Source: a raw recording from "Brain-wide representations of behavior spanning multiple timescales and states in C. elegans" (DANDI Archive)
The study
The authors record calcium in neurons across the head of freely crawling adult C. elegans while measuring locomotion and feeding, and ask how neurons represent behaviour, over which timescales, and how this depends on the animal's state.

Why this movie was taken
It is one of many recordings made for that collection, not chosen for what it shows. Young adult, NeuroPAL strain SWF702, no stimulus. Spots are neuronal nuclei, not identified here. Left: GCaMP (brighter with calcium) as recorded on the tracking stage. Top right: the same, centred and rotated to steady the head. Bottom right: calcium-insensitive red markers, aligned alike; changes shared with this panel are motion or focus. Nose direction is not stated; the picture may be mirrored. Each of 100 frames is a maximum projection of one volume, about 0.6 s apart, 0 to 59.55 s, from volumes 241-340 of 1600. Pixel 0.36 µm; fixed contrast per channel, gamma applied. Depth is lost, nuclei can overlap, and fast movement smears them. Bleaching is uncorrected. Separately recorded behaviour: reversals at 0-7.8, 15.1-27.7 and 42.7-59.6 s; pumping rate 0 throughout.

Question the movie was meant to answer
Does GCaMP brightness of any nuclei change, independently of the red channel, and does any change relate in time to crawling direction?

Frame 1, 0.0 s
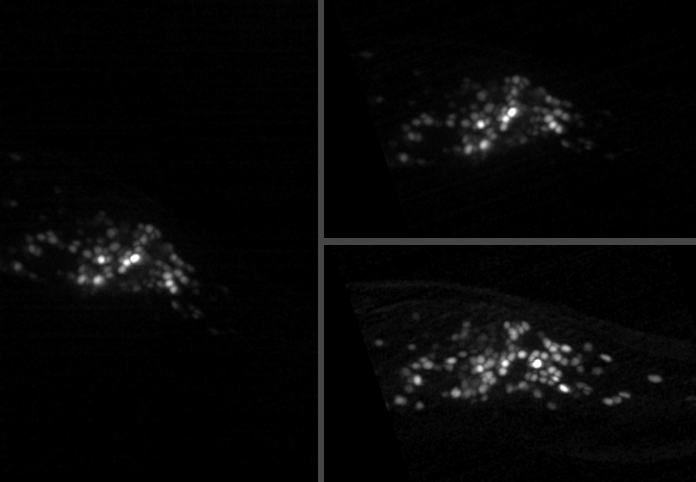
The worm's head ganglia, packed around the pharynx and nerve ring, are already partway through a reversal: the behaviour record puts the animal in reverse from 0 to 7.8 s, with no pharyngeal pumping. Each spot is a neuronal nucleus. Nuclear GCaMP follows calcium that rises when a neuron depolarises, smoothed over a second or more by calcium entry into the nucleus and the sensor's kinetics.

In other work, command interneurons such as AVA, with partners such as AVE and RIM, are active during reversals, while AVB and RIB favour forward crawling. Mutual inhibition and shared modulators help keep these groups in opposing states, and ventral cord motor neurons carry out the command. The experiment asks which neurons follow those switches in an animal free to move.

GCaMP is uneven now: a small cluster in the middle of the ganglia and a few nuclei on either side are much brighter than their neighbours, while the nuclei brightest in the red marker are only modest in GCaMP. The pattern therefore does not simply copy marker expression or focus. Some bright cells may be reversal-active, but one frame cannot separate high calcium from high GCaMP expression. The test is whether they dim when reversal ends, while their red signal holds.

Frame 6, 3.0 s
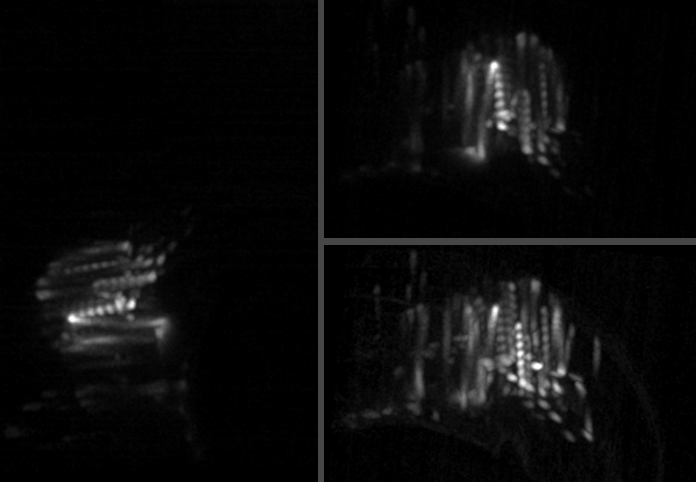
The worm is still reversing and bends its head region deeply, so the ganglia curve into an arc by 1.8 s and have swung steeply round by 2.4 s. Body-wall muscle on the concave side is probably shortening while the opposite side relaxes. From other work, A-type motor neurons drive backward body bends and D-type neurons inhibit the opposing muscle, while head motor neurons such as SMD and RMD shape head bending. None is identifiable here, nor is the bend's dorsal or ventral side.

The brightest central GCaMP nuclei keep their lead through 2.4 s, without a matching lead in the red marker. That fits sustained activity during reversal, but equally high baseline expression. By 3.0 s fast displacement smears nuclei into streaks and beaded rows in both channels, the beads being the same nuclei caught at successive depths. No calcium change can be read there; the switch at 7.8 s remains the test.

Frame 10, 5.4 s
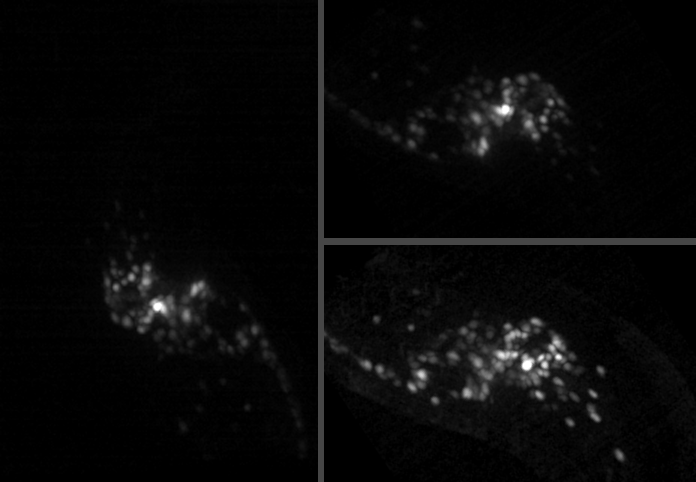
The worm is still reversing, and its deep bend now sits in the head rather than the neck. At 3.6 s the tissue behind the ganglia runs fairly straight; by 5.4 s it curves the opposite way, while the anterior nuclei stay angled inward by roughly 45°. In other work, backward waves travel from tail to head, so muscle behind the ganglia has probably switched sides while the older bend persists nearer the nose.

A file of nuclei trailing back from the ganglia is probably the start of the ventral nerve cord, where motor neurons carry the reversal command. If so, the nose lies at the other end and the head bend is ventral, which revises the earlier note that its side could not be told. The file sharpens in both channels, so this is not a calcium rise.

Once movement slows, the central GCaMP nucleus is again the brightest, while a different neighbour leads in the red marker. Its lead survived the displacement, but its core sits at the display ceiling, so moderate calcium changes there would be hidden. No other nucleus shows a clear, sustained calcium change yet.

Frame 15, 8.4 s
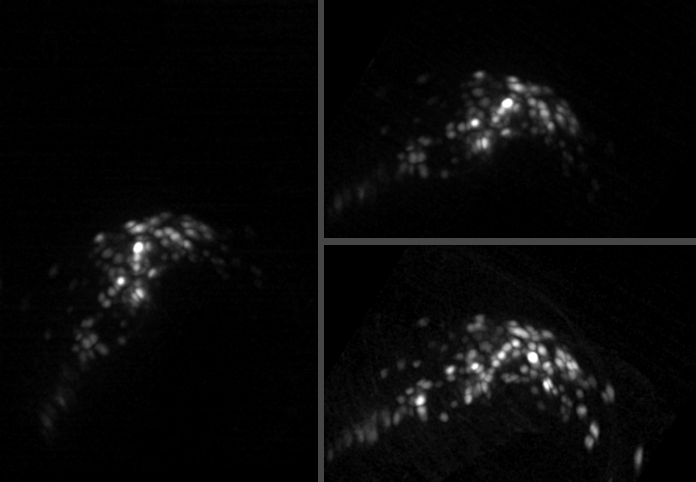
The worm ends its reversal and bends its head again, probably setting a new heading for forward crawling. The ganglia are nearly straight by 7.2 s, then arch deeply by 8.4 s, with the tissue behind them now curving the same way. The bend is toward the presumed ventral cord, so it is probably ventral. In other work, reversals often end in ventral turns helped by SMDV and RIV, but neither can be identified here.

The central nucleus stays brightest in GCaMP through the straightening, the new bend and the recorded switch at 7.8 s, again without leading in the red marker. One frame after the switch is too soon to rule out reversal activity, because nuclear calcium and the sensor decay slowly.

Just behind it, a second nucleus stands out more in GCaMP from about 6.6 s, but its red signal rises in step and their ratio stays near 1 on the display scale, so focus or motion explains this better than calcium. Two nuclei toward the presumed ventral side are nearly twice as bright in GCaMP as in red, as they were at 0.0 s, so they too may be reversal-active. The anterior nuclei brighten in both channels, which points to motion or focus.

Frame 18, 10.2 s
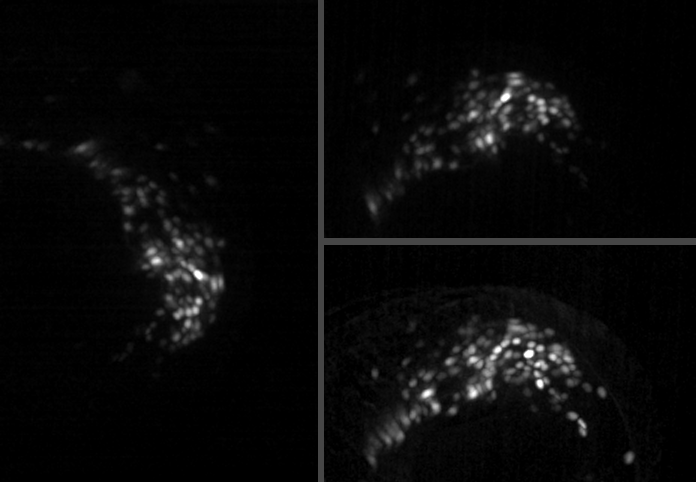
The worm turns its head onto a new heading as it changes from reverse to forward crawling. In the stage view the head swings through about 120° in 1.8 s, keeping the same presumed ventral bend, and the tissue behind curves along with it. This fits a post-reversal ventral turn, probably maintained by contraction of muscle on that side; whether it is a full omega turn cannot be told with only the head in view.

The central nucleus is still brightest in GCaMP at 10.2 s, about 2.4 s after reversal ended, while another nucleus leads in the red marker. Its core is at the display ceiling, so a partial fall would be hidden and persistence cannot yet argue against a reversal signal. In other work, AVA calcium peaks around the end of a reversal and then decays slowly (PMC8439659).

The second nucleus, just behind it, still matches its red signal at 9.0 s, but by 10.2 s its ratio to red has dropped by about a fifth. The ratio in the brightest ventral-side nucleus also slips, from about 1.8 to 1.5. Calcium may be starting to fall in both after the reversal, though motion or overlap could contribute.

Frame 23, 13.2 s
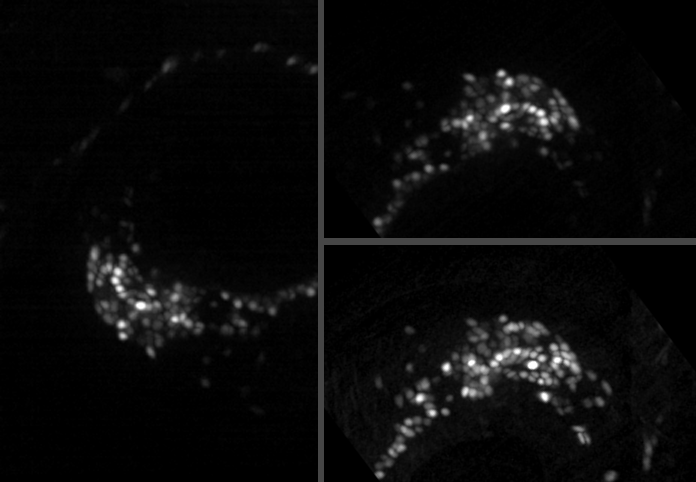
The worm carries its ventral turn into a nearly closed loop, as its head leads forward crawling around a tight curve. The head swings steadily through more than a right angle, and the presumed ventral cord now shows along much of the loop's inner edge, until by 13.2 s a stretch of body lies across from the nose. That updates the earlier doubt: this looks like an omega-type turn, though contact or crossing is not seen. In other work, sustained ventral muscle contraction makes such turns, reorienting the animal after a reversal.

The central nucleus remains the brightest in GCaMP, still at the display ceiling. The nucleus behind it keeps a steady red signal while its GCaMP-to-red ratio drops to about 0.7, from about 1 when reversal ended. The ventral-side nuclei drop too, to about 1.1 from 1.8. Calcium has probably declined in both since the worm went forward.

Just anterior to the central nucleus, a row gains about a third in GCaMP but only 6-14% in red, and a red-poor nucleus beside it rises by half with no red change. Calcium there has probably risen with the ventral turn. In other work SMDV activity goes with ventral turns (PMC13661047) and RIV is turn-associated (PMC10617738), but these cells are unidentified. Another red-poor nucleus, close behind the central one, also starts to brighten.

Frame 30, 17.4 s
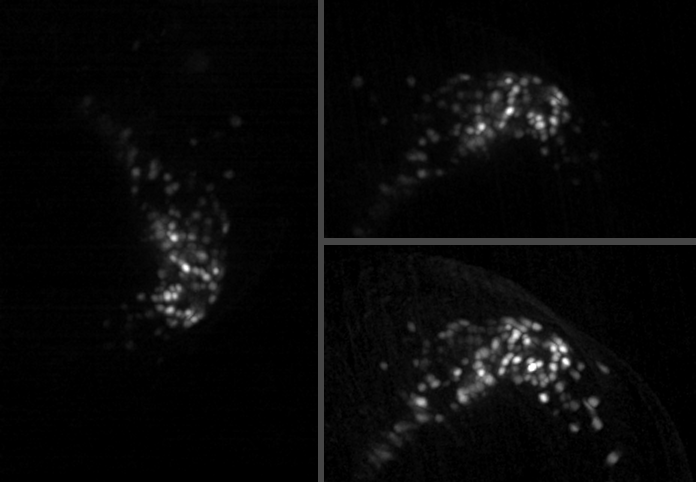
The worm breaks off its forward turn and backs up, probably along the track it has just made. Up to 14.4 s the head holds its tight ventral curl, with the body still lying across from the nose. By 15.6 s, just after the recorded switch to reverse at 15.1 s, the head is being drawn out of the loop, and it then rotates more than a right angle back the opposite way. The ganglia stay ventrally arched, so the muscle on that side has probably not fully relaxed.

The central nucleus drops clear of the display ceiling except at its very centre, losing at least a fifth of its GCaMP by 17.4 s. Its brightness is therefore not simply tonic; a slow decline after the first reversal fits. The nucleus behind it does the reverse: its ratio to red, lowest near 0.7 at 14.4 s, climbs to about 0.96 by 17.4 s with red steady after 15.6 s, so calcium is probably rising with the new reversal.

The red-poor nucleus close behind the central one peaks at 13.8 s and falls by about half once the worm backs up, which suits a forward-favouring cell. The anterior row stays prominent through 14.4 s and its red-poor neighbour through 15.6 s, then both fade as the loop opens, supporting a link to the ventral turn.

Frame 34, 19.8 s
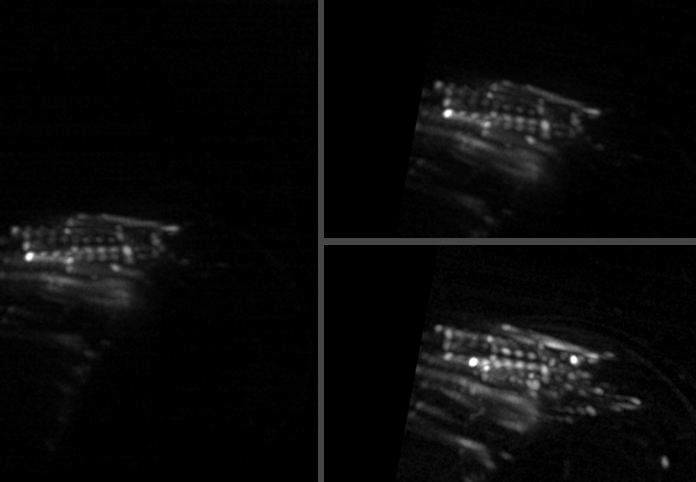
The worm keeps backing out of its ventral loop, probably retracing its curved track. The tissue behind the ganglia swings through roughly another right angle by 19.2 s while the ganglia remain arched toward the presumed ventral side, so muscle there is probably still shortened. Up to 18.6 s the turning is smooth. The head then shifts abruptly and by 19.8 s its nuclei smear into streaks and repeated beads in both channels. A faster phase of reversal could do this, but stage correction adds to the apparent speed.

The central nucleus begins to brighten again, from its low point at 17.4-18.0 s to the edge of the display ceiling at 19.2 s, about 4 s into the reversal. Red rises somewhat at the same spot, so focus may add to it, but delayed reversal activity is a good candidate. The nucleus behind it looks weaker by 18.6 s, but its red signal falls equally and their ratio stays near 1, so its reversal-linked rise has held. The red-poor nucleus between them and the ventral cord side continues to fade. The final frame cannot test calcium there.

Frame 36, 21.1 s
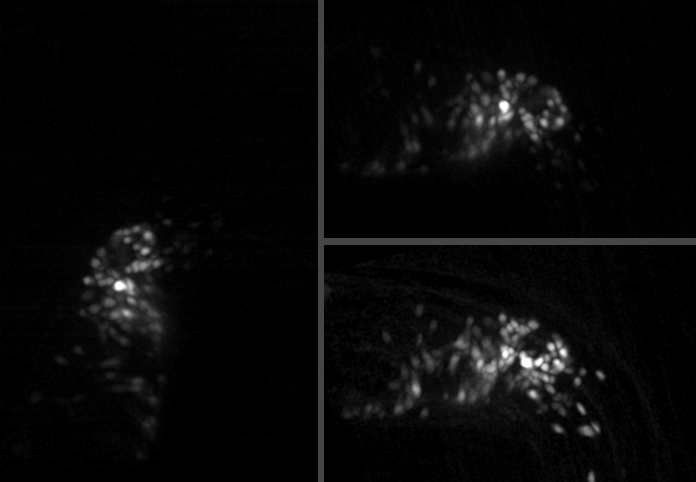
The worm continues its reversal, and its ventral bend now sits mainly in the head. By 20.5 s the nuclei are sharp again, so the smear at 19.8 s was a brief fast displacement. By 21.1 s the presumed ventral cord runs straighter behind the ganglia, while the anterior nuclei still point roughly at right angles to it. In other work, backward waves travel from tail to head, so the neck is probably relaxing as the bend passes forward, though this rests on one step between sharp frames.

The central nucleus is back at the display ceiling about 6 s into reversal, while its anterior neighbour leads in red. This completes the recovery begun near 18.6 s and favours a signal that builds during reversal, although red is also strong at this spot in the deep bend. The nucleus behind it is modestly distinct, with a ratio to red near 0.9, so its activity persists. The ventral-side nuclei are blurred here and show no clear excess over red.

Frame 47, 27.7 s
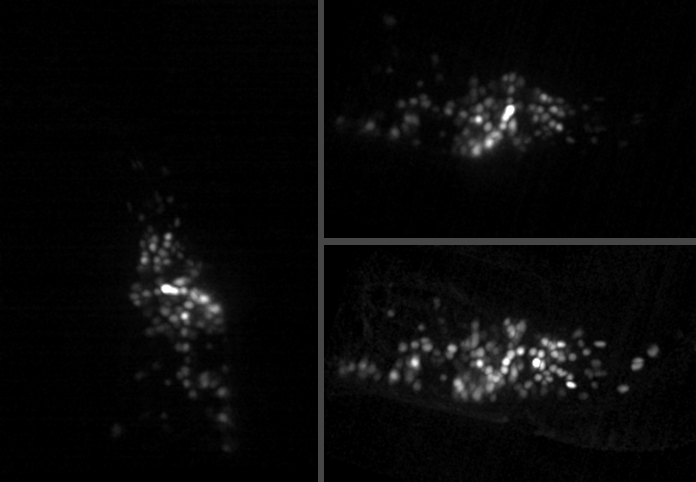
The worm finishes its reversal through one more cycle of head bending. The earlier bend straightens by 22.3-23.5 s, a shallower bend toward the presumed ventral side builds through 25.3-26.5 s, and the head unbends by 27.7 s, the recorded end of reversal. This probably reflects muscle on the two sides of the neck alternating as it backs up.

Behind the central nucleus, a row of nuclei toward the presumed ventral side gains GCaMP over red in mid-reversal: the ratio climbs from about 1.1 at 21.1 s to nearly 2 by 25.3 s and holds there. The row becomes most conspicuous at 27.7 s, but red brightens by the same factor in that last step, so focus explains it. Calcium has therefore probably built up there late in the reversal, through both straightening and renewed ventral bending.

The central nucleus remains brightest, at the display ceiling, and the nucleus behind it holds its ratio near 0.9. The central nucleus's elongation at 26.5-27.7 s could come from motion or an overlapping neighbour; a left-right pair seen through one another is one possibility.

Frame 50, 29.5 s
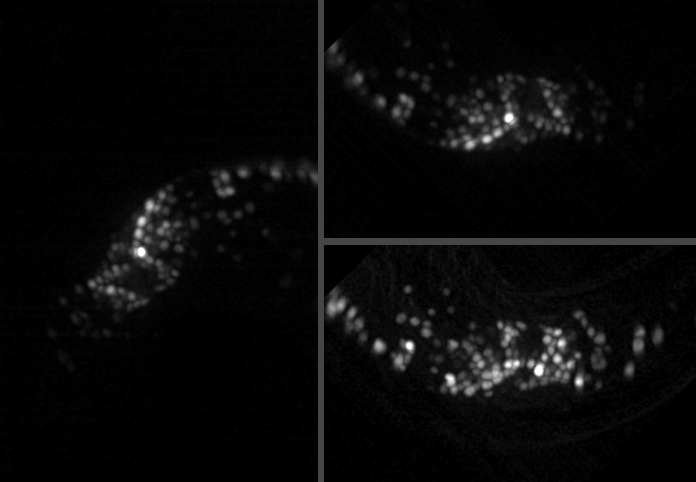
The worm starts forward crawling with a sharp turn toward its dorsal side, if the file of nuclei behind the ganglia is the ventral cord. Its head swings through nearly 120° in 1.8 s, and by 29.5 s that file lies on the outer edge of the curve, unlike in the earlier loop. Dorsal neck muscle is probably shortening while ventral muscle relaxes.

The row on the presumed ventral side stays prominent in GCaMP through 29.5 s. Its ratio to red eases only from about 1.9 to 1.7, so the calcium raised during reversal is probably lingering, partly through slow decay of calcium and sensor. The dorsal direction of this turn argues against the row being ventral-turn neurons such as SMDV or RIV.

The central nucleus remains brightest but is compact by 28.9 s, so the earlier elongation was motion or a neighbour that has since separated or dimmed. The nucleus behind it also loses prominence after reversal ends. Falling calcium is possible, but its red signal becomes less distinct too.

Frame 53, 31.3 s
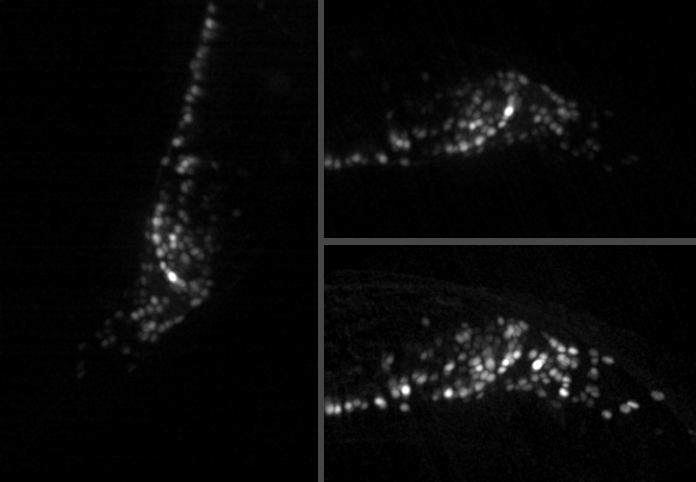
The worm is settling into forward undulation: its dorsal turn is passing back along the body as the nose starts bending the opposite way. At 29.5 s the tissue behind the ganglia still curves strongly toward the dorsal side. By 31.3 s the presumed ventral cord runs nearly straight there, while the anterior nuclei angle toward the ventral side. In other work, forward waves start at the head and travel tailward, with B-type motor neurons in each segment sensing the bend ahead, so ventral neck muscle is probably now shortening as dorsal muscle behind it relaxes.

The ventral-side row in GCaMP remains prominent at 30.1 s but stands out less by 31.3 s: its ratio to red falls from about 1.7 to 1.3 while red holds. Calcium is probably declining there a few seconds after reversal ended, as in the first forward run, though the changing bend may contribute. The nucleus behind the central one, distinct again in red, now has a ratio near 0.6, against 0.9 at the end of reversal.

The central nucleus stays brightest, still at the display ceiling, about 3.6 s into forward crawling. Close behind it, the red-poor nucleus that brightened in the first forward run is rising again. The central nucleus's elongation returns at 31.3 s as the head bends ventrally, favouring tilt or an overlapping neighbour over new activity.

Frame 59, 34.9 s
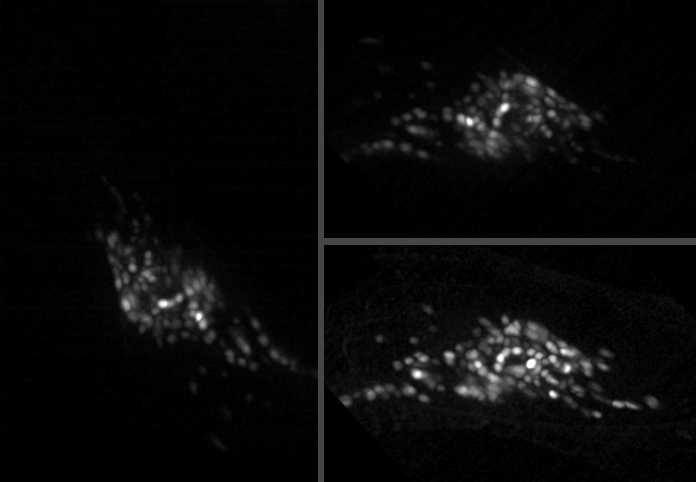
The worm carries its forward-crawling ventral bend back from the nose through the ganglia, steering its head round by more than a right angle. The bend deepens steadily, and by 34.9 s the presumed ventral cord also slopes toward the inside of the curve. Ventral neck muscle is probably still shortening as the wave passes tailward.

A red-poor nucleus behind the central one climbs to rival it in GCaMP by 33.7-34.9 s, with little change in red, and a fainter red-poor partner beside it brightens too. Calcium has almost certainly risen in both. They are not the nucleus that followed the reversals: that neighbour is about three times brighter in red, and its ratio to red sinks from 0.6 to 0.4 over the same seconds. A forward-favouring signal fits, since a red-poor nucleus in this place also rose in the first forward run; ventral bending, common to both, could be the drive.

The central nucleus, at the display ceiling until 31.9 s, now starts to dim. The ventral-side row falls to about equal with its red signal by 33.7 s, while nuclei are still separable, so calcium has probably dropped there too. The central nucleus's elongation now resolves into closely packed neighbours, also seen in red, supporting overlap.

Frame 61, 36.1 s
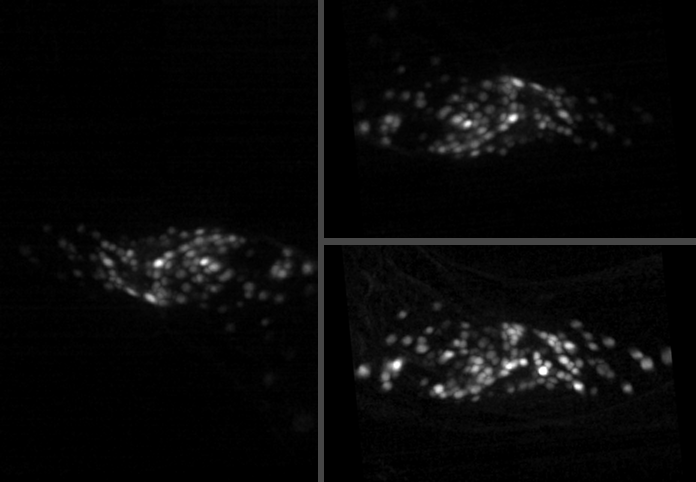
The worm partly undoes its ventral bend while still in recorded forward crawling. Its head swings back by about 35° toward the presumed dorsal side, and by 36.1 s the ganglia lie nearly in line with the tissue behind, keeping only a shallow arch. Ventral neck muscle is probably relaxing as dorsal muscle takes over, the next half-cycle of undulation. The presumed ventral cord is no longer a clear file, so a slight roll or its exit from view limits this reading.

The red-poor nucleus behind the central one stays prominent in GCaMP through the unbending, with only modest red signal. Its persistence in sharper frames strengthens the calcium candidate and weakens a tight link to ventral bending, although 1.2 s is short against slow decay. The ventral-side row separates into distinct nuclei in both channels, yet they remain no brighter in GCaMP than in red. Its fading was therefore a real calcium fall, not only crowding and blur. The central nucleus keeps its reduced brightness.

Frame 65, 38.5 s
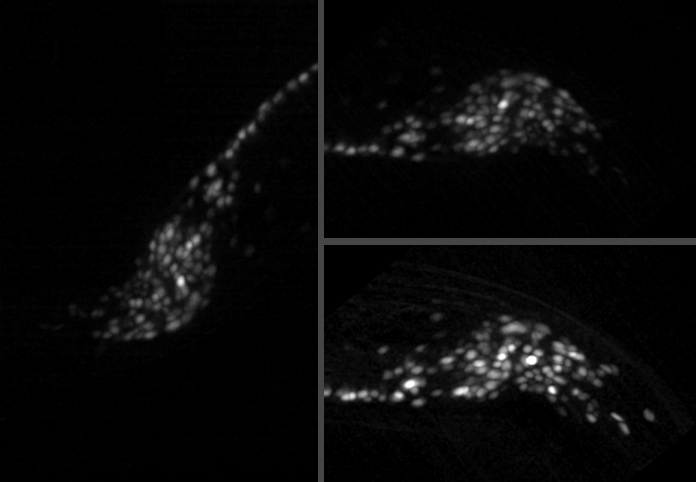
The worm completes a dorsal half-cycle of forward undulation and starts the next ventral one. From 36.1 to 37.3 s its head swings toward the presumed dorsal side. The ventral cord reappears as a clear file of nuclei by 36.7 s, on the outside of the curve. This supports the earlier reading of a dorsal swing. By 38.5 s the cord runs nearly straight behind the ganglia while the anterior nuclei angle ventrally, so the dorsal bend has moved tailward and ventral muscle near the nose is probably shortening.

The red-poor nucleus behind the central one dims steadily, by about 30% from 36.1 to 38.5 s, with no loss in red. Its calcium has probably sagged within forward crawling, so it does not follow direction alone. The fall accompanies the dorsal swing, but one cycle cannot establish a bending link.

The central nucleus also keeps dimming, and from 37.3 s no part of it reaches the display ceiling, for the first time in the recording. Red at the same place does not fall to match. With about 10 s of forward crawling behind it, its calcium is probably running down from the level it held in reversal.

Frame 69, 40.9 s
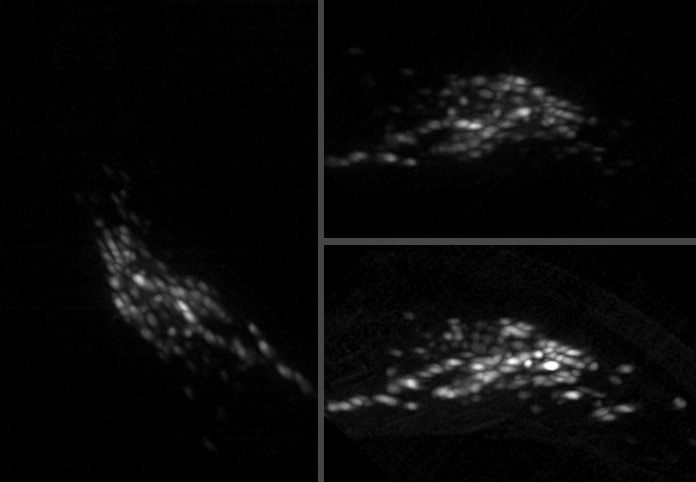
The worm carries its ventral half-cycle back through the neck and turns roughly a right angle while still crawling forward. The tissue behind the ganglia sweeps sideways fastest at 39.1 s, smearing the presumed cord in both channels while the anterior nuclei stay sharper. The head remains arched ventrally through 40.3 s and flattens somewhat by 40.9 s, so ventral neck muscle probably shortened and is now easing. Nuclei then stretch along the body axis in both channels, so motion blurs that last frame.

Just behind the central nucleus, the closely packed red-poor pair brightens again in GCaMP. By 39.7-40.3 s one of the pair exceeds the central nucleus, about 50% above its 38.5 s level, with much less gain in the red marker. Its calcium has probably risen twice within this run, both times with a ventral bend, and it also rose in the first run's ventral loop. Forward crawling with ventral bending is the best common factor so far.

The central nucleus loses its lead and is now over 30% below its level in reversal, with red at the same spot holding up in the sharp frame at 40.3 s, so lower calcium explains this better than overlap. The red-rich nucleus behind it also stays low, at about 0.4 of its red signal.

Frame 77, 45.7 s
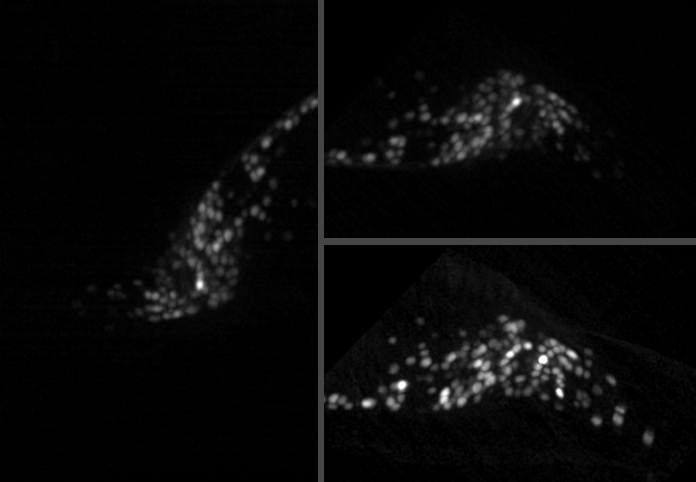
The worm stops its forward run and reverses, and the switch comes before its large change in posture. Its head holds nearly the same heading, only shallowly arched, through 43.9 s, just after the recorded reversal onset at 42.7 s. The tissue behind then swings through roughly a right angle by 45.7 s, leaving the ganglia bent sharply toward the presumed ventral side and the neck behind curving slightly the other way. Ventral muscle around the ganglia is probably shortening, with dorsal muscle shortening further back.

The red-poor pair behind the central nucleus stays prominent in GCaMP through 42.7 s, fades from 43.3 s and does not recover with the deep ventral bend. So ventral bending alone does not drive it; this is the second time it has fallen as a reversal began, which favours a forward signal modulated by bending.

The central nucleus, at its lowest from 42.7 to 45.1 s, regains a strong lead by 45.7 s without a gain in red, so its calcium is probably rising, about 3 s into reversal. The red-rich nucleus behind it rises from 0.4 to 0.65 of its red signal over the same seconds, with red near constant. Both repeat what they did in the previous reversal.

